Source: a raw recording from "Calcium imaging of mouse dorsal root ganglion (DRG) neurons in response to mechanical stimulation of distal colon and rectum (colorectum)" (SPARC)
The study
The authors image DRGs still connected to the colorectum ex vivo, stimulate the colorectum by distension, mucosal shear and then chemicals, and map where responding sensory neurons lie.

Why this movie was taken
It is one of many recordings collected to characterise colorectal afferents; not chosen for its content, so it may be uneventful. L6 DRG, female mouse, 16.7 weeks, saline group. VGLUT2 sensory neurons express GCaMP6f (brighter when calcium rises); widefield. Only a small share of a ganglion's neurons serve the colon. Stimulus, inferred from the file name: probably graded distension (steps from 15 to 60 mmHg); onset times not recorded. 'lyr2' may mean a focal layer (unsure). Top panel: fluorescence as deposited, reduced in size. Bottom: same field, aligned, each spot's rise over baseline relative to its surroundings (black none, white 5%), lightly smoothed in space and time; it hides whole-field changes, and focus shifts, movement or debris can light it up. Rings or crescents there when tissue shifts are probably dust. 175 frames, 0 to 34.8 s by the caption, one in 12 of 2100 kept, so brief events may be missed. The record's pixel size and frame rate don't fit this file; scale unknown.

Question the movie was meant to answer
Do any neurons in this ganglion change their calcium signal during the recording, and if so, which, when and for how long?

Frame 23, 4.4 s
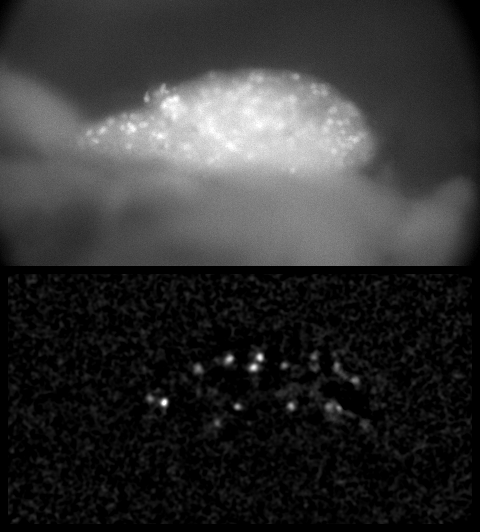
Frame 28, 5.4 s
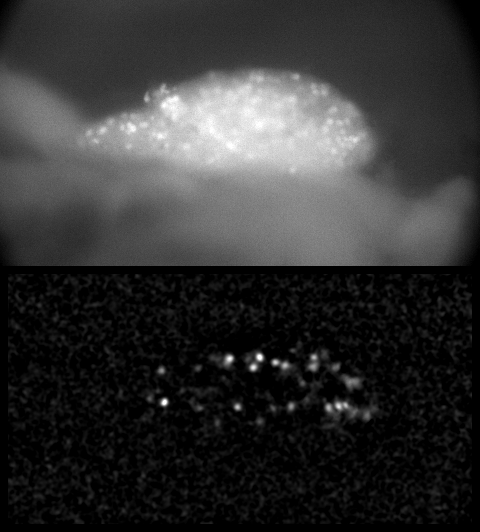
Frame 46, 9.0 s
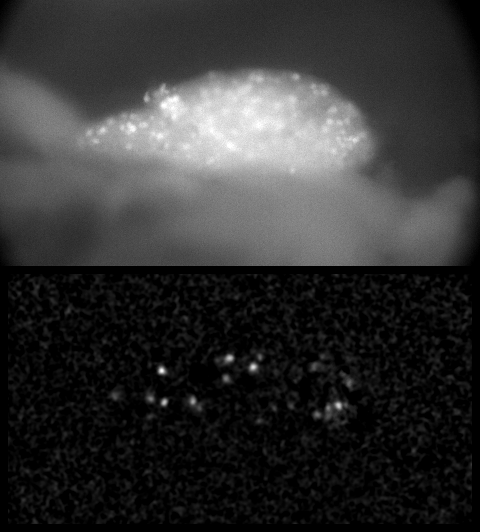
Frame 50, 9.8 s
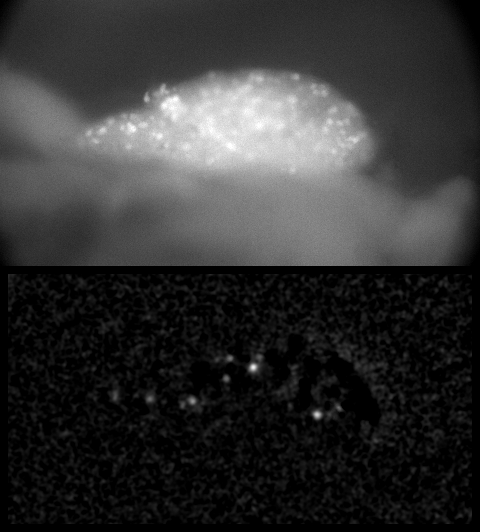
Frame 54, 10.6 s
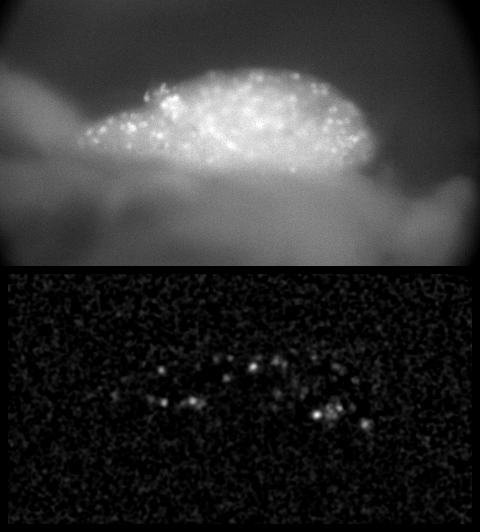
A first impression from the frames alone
Total response stays level while its members change from step to step. Seen: step 1 lights two or three low-cluster somata and a few dome-top cells; step 2 a tight slanted row; step 3 a ring of cells around a dark centre; step 4 a denser set of discrete spots with a long rim arc. The regional average stays near 4-5% in each (notes). A saturated low-threshold population should repeat the same map. Inference: different afferents may be recruited as others fatigue or adapt, so pressure would be carried by which cells fire more than by the sum. Alternatively, larger pulls bring different somata into focus, and the slanted row could be edge misregistration.

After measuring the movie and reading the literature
Mostly the same gut neurons answer each stretch
In one mouse sensory ganglion, four presumed stretches of the attached colon lit mostly the same nerve cells (25 of 26 spots on the rounded side brightened every time), and the apparent swapping of cells in the processed map depends largely on how the baseline is subtracted.

The reader saw four pulses with a similar overall signal but different lit cells, and proposed that pressure is carried by which cells fire. The pulses and map patterns are there, but the exchange of members did not survive the test that matters most.

That test is the baseline. Brightness does not return fully to rest between steps: 0.9-1.2% remains across the dome. If each step is compared with its neighbouring rests, 4 of 26 dome sites rise and 5 fall between steps 1 and 4. Compared with the initial rest, 12 of 28 rise and none fall. Without subtracting each spot's surroundings, 25 of 26 brighten in every step; that figure includes spill-over light, and with subtraction it is 21 of 28. The lower panel uses a baseline and surround subtraction, and a cell inside a brightening cluster can vanish from it. The processed view could therefore produce much of the apparent replacement. The movie also keeps one raw frame in 12, which limits brief events but should matter less for plateaus.

Something remains. Relative weights change: step 1 versus 4 correlates 0.70 from the initial rest, against 0.91-0.97 within steps. Two isolated spots outside the dome change membership: one stops after step 2, one answers only step 4. Among the other distension movies only one, with weak signal and 11 sites, shows strong discordance under both baselines.

Movement is an incomplete explanation. Uncorrected differences follow the image gradient, but the panel's differences do not (at most 0.11). A 0.1 px error can still fake 1.2% at a spot. Uniform defocus strong enough to matter would probably have been detected; cells entering focus from another depth are not excluded.

The level total is also fragile: only 10-15% of the rise is soma-scale, and none of three other distension movies is clearly level.

The ordinary explanation is that mostly the same distension-sensitive afferents answer each step, several growing along the series. The same laboratory already describes cells answering all four pressures beside cells needing higher pressure. The nearest opened paper, PMC6513768, counts those classes; only the step-to-step numbers in this one ganglion are left as new. Adaptation, fatigue, threshold and time are untested, because pressure was presumably only ascending, step pressures are inferred, and neither repeats at equal pressure nor a z-stack exist here.

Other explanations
1. Real exchange of members at constant sum, as a pressure code: about 4%. Needed tests: repeated equal pressure and reversed order (cannot be run here); loss of dome members from the initial rest (came out 0 of 28); level total elsewhere (0 of 3 clearly).
2. Motion makes the map change: about 6% as main cause. For: displacement 0.22, 0.64, 1.16, 1.16 px; uncorrected differences at steps 2-4 follow the vertical gradient, r 0.71-0.79; a 0.1 px error alone can make up to 1.2% at soma scale, so small changes are unsafe. Against: bottom-panel differences correlate at most 0.11 in size with that gradient and 0.51-0.67 with corrected differences.
3. Focus change: about 10% as main cause, likely a contributor. Sharpness was constant (left 3.96-4.00, right 2.29-2.36%). Positive control: a blur of 0.5 px would lower it to 3.82 and 2.17 and be detected; 0.3 px leaves it unchanged, so is missed, but changes dome spots by at most 0.03%. This tests uniform in-plane blur only, not cells from another depth moving into focus.
4. Threshold recruitment of higher-threshold cells on top of the shared set: compatible with the best explanation; growth in 12 of 28 and (111,160) at step 4 only fit, but pressure and time rise together.

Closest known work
PMC6513768 (opened in parts), nearest: same lab, 791 lumbosacral colorectal neurons, graded 15-60 mmHg, LT and HT classes side by side in L6. Same: cells answering all pressures beside later-recruited cells. Differs: class counts, deliberately not amplitude; no step-to-step vectors in the passages read. Left as new: only the numerical step-to-step comparison in one ganglion.
PMC7991386 (opened): same method and classes; its counts are from 12 male mice, this mouse is female.
PMC6288476 (opened passages): review; low-threshold wide-range and high-threshold colorectal afferents with differing adaptation, from electrophysiology.
PMC3791392 (search result only): stretch-evoked firing of mouse colon afferent endings.

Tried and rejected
Rigid phase correlation under-read movement (0.1-0.4 px; local tracking to about 1.2 px), probably because fixed illumination dominates. Edge motion as cause of the slanted row: not supported; a row at y about 130, x 328-345 remains after tracking, strongest at step 1. My earlier reading that 5 dome cells shrink or drop out: withdrawn, as it vanishes (0 of 28) with an initial-rest baseline. My earlier weight on 3 of 26 changes at equal displacement: withdrawn, as the within-step null gives 1-2. Cell-by-cell matching across layers: weak (reference match r 0.73-0.89 for distension movies). Sites were picked on peak response, which favours detection in at least one step.

